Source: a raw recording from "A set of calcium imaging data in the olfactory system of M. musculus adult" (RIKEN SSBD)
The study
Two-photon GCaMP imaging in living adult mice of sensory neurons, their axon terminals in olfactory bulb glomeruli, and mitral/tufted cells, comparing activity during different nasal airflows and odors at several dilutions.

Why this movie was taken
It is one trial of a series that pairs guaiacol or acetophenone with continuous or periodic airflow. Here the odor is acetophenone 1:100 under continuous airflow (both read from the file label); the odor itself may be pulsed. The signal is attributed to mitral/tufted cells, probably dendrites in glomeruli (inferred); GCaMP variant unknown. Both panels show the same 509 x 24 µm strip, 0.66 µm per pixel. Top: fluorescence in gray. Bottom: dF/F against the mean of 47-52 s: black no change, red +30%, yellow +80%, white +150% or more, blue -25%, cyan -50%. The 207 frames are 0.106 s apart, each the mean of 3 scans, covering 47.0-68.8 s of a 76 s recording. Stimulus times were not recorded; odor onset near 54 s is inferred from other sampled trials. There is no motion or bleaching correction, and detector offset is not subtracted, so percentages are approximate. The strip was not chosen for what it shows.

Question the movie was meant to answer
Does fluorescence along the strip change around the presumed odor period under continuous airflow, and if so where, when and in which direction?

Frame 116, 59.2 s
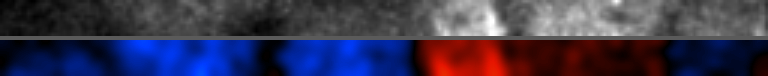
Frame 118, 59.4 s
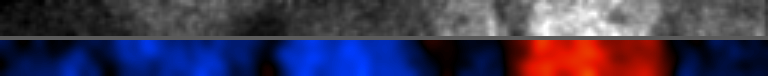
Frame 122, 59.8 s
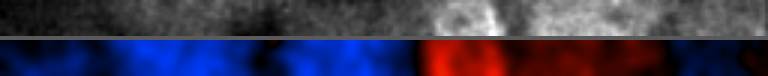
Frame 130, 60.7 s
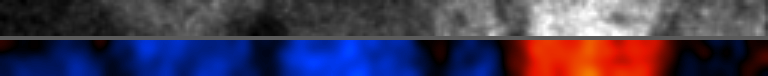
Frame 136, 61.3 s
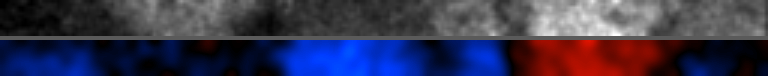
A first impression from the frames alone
The last volley lasts longer when the neighbour misses its beat: the next odor pulse may normally cut each volley short. Seen: after the neighbour's peak near 60.4 s, the third glomerulus bursts strongly (60.7 s), is still clearly raised at 61.3 s, and reaches baseline only by about 61.6 s, while the neighbour stays below baseline. Earlier volleys collapsed within about 0.2 s. The third also dimmed at 55.0 s, at the neighbour's first peak. Inference: each pulse may excite the neighbour and suppress the third, so that the third fires between pulses as an off or rebound response and tapers slowly when no pulse comes to end it. A longer response latency, or a last slow wash-out of odor, could look the same.

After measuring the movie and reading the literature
Last burst outlasts a pulsed odor train
In three of three acetophenone recordings of one strip of a mouse's smell-processing brain region, one patch glowed in bursts between what appear to be odor puffs, and its final burst lasted about twice or more as long as most earlier ones; whether a new puff normally cuts each burst short is likely but untested.

What is untested comes first. No pulse was omitted mid-train, there is no odor or airflow trace, and sensory axons were not imaged. Predicting the last volley from the train alone favoured suppression by the next pulse in one of three movies and nearly tied in two.

What is seen is firm but narrow: one glomerulus, presumably one animal. Under acetophenone, E bursts in antiphase with its neighbour D, which peaks ten times at 0.60 s. Guaiacol trials show ten peaks over nearly the same period, so I infer ten pulses, and the neighbour's 'missed beat' is probably just the train's end. E's last volley outlasts 24 of 24 earlier ones in 3 of 3 movies: 0.80 s against 0.26-0.42 s above +30%, and 0.93-0.98 s against at most 0.54 s above +70%. At the phases when the next pulse was due, E exceeded all six aligned train cycles in each movie. Averaging three scans per frame, the choice of excerpt, display scaling, motion or saturation could not lengthen one volley by this much.

The cause is less certain. For a cut by the next pulse: E dips before its first excitation in 82; a response with an early negative lobe fits all the data better in 3 of 3; and in 2 of 2 periodic-airflow trials, when odor stops but airflow cycles continue, E varies by only 0.22-0.24 per cycle, close to plain airflow. This suggests odor, not airflow alone, shortens volleys.

Against it: the first dip is weak in 83 and 84. In those two trials E turns down 0.02-0.10 s before D turns up in 16 of 16 cycles, and before the arrival time estimated from A and C's first response, so the timing marker or the account is off. In 82, E still falls by 0.30 with no pulse, nearly as much as the smallest in-train fall of 0.33. D follows plain airflow in 83 and 84, so it is not a verified odor monitor and flow ripple remains possible in 82.

D is an unlikely source of suppression, because it cycles on while E's volley continues. Simple rebound is weakened, though not excluded, by its absence after guaiacol. Lingering low-level acetophenone is the main rival.

The nearest paper opened reports OFF responses in juxtaglomerular interneurons; coupling to odor pulses is also known. What is left as new is the lengthened last volley in one presumed mitral/tufted glomerulus. The probable source paper could not be opened and may plot it.

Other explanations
- Wash-out or low residual acetophenone in a glomerulus preferring low concentration (28%). Untested: no odor sensor. For: A and C collapse after one strong pulse. Against: in 82 D's last peak is not prolonged, and A, B and C end on time after guaiacol in 2 of 2; neither reports acetophenone at E's inputs.
- Fixed excitatory response at longer latency (10%). For: hold-out nearly tied in 2 of 3; E turns down at or before D's upturn in 83 and 84. Against: notch predicted near 61 s is absent in 82 and only shallow in 83 and 84.
- Extra or longer final pulse (3%). Against: ten regular peaks in D and in guaiacol A and B.
- Inhibition from outside the strip, or changed gain at train end (4%; not testable). B rises after 60.4 s in 82.
- Flow rather than odor cutting the volley under continuous airflow: not excluded in 82. D follows plain airflow in 83 and 84 (0.30 and 0.29 before odor, 0.27 and 0.27 during), so its rhythm in 82 could mark flow ripple from the odor valve.
- Display or processing (under 2%). The view is one optical plane of a 24 um strip, not known to be a projection; each frame averages three scans (0.106 s), which blurs peaks and limits lags of about 0.1 s but cannot stretch one volley by 0.4 s or more. Gamma and smoothing act alike on every volley. The excerpt runs 7 s past the volley, so it is not cut off; its choice affects only the baseline. Indicator decay does not set the tail: in-train falls reach 1.8-2.5 per s in 82, the tail 1.2.

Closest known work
Nearest opened: PMC3578271 (by keyword), mouse juxtaglomerular neurons with OFF responses whose latency grows with stimulus length. Same: activity tied to odor offset. Differs: interneurons and single pulses of about 2 s. Left as new: in one presumed mitral/tufted glomerulus, a last volley longer than 24 of 24 earlier ones when a pulse train ends, in 3 of 3 trials.
- PMC9145232 (by keyword): mitral/tufted cells couple to 2-20 Hz odor pulses under roughly constant flow; blocking inhibition alters coupling. Closest stimulus; passages read do not describe a longer last response.
- PMC6397952 (by keyword): mitral/tufted cells selective for concentration increments or decrements; differs in using steps across sniffs.
- PMC8059884 (by keyword): diverse glutamate and calcium dynamics, including prolonged increases after odor offset; suppression usually came with reduced glutamate, which speaks against lateral inhibition. No test of interruption by a pulse.
- PMC6597857 (by keyword): inhalation-linked suppression, rare in mitral/tufted cells.
- PMC8127944 (by keyword): glomeruli track plumes; offset dynamics excluded.
- PMC11908152 (opened, searched words had no match) and PMC7335155 (abstract only): background for the wash-out rival.

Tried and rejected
- Neighbour D as cutter: D swings on while E's volley continues in 2 of 2; E turns first in 16 of 16 cycles of 83 and 84.
- Airflow alone as cutter: post-odor cycles vary E like pre-odor airflow in 2 of 2. Not tested for 82.
- Generic rebound: no volley after guaiacol in 2 of 2, a weak test because guaiacol did not excite E.
- Positive-only delayed kernel: worse when all data are fitted (3 of 3), but nearly tied on hold-out in 2 of 3, so not rejected.
- Kernels of 0.9-1.2 s: both models predict the last volley poorly, so the result depends on kernel length.
- Clear first-pulse dip in all movies: not met; clear only in 82.
- Fall across the missing pulse's window as a discriminator: works in 83 and 84, not in 82.
- Motion, saturation, indicator decay.

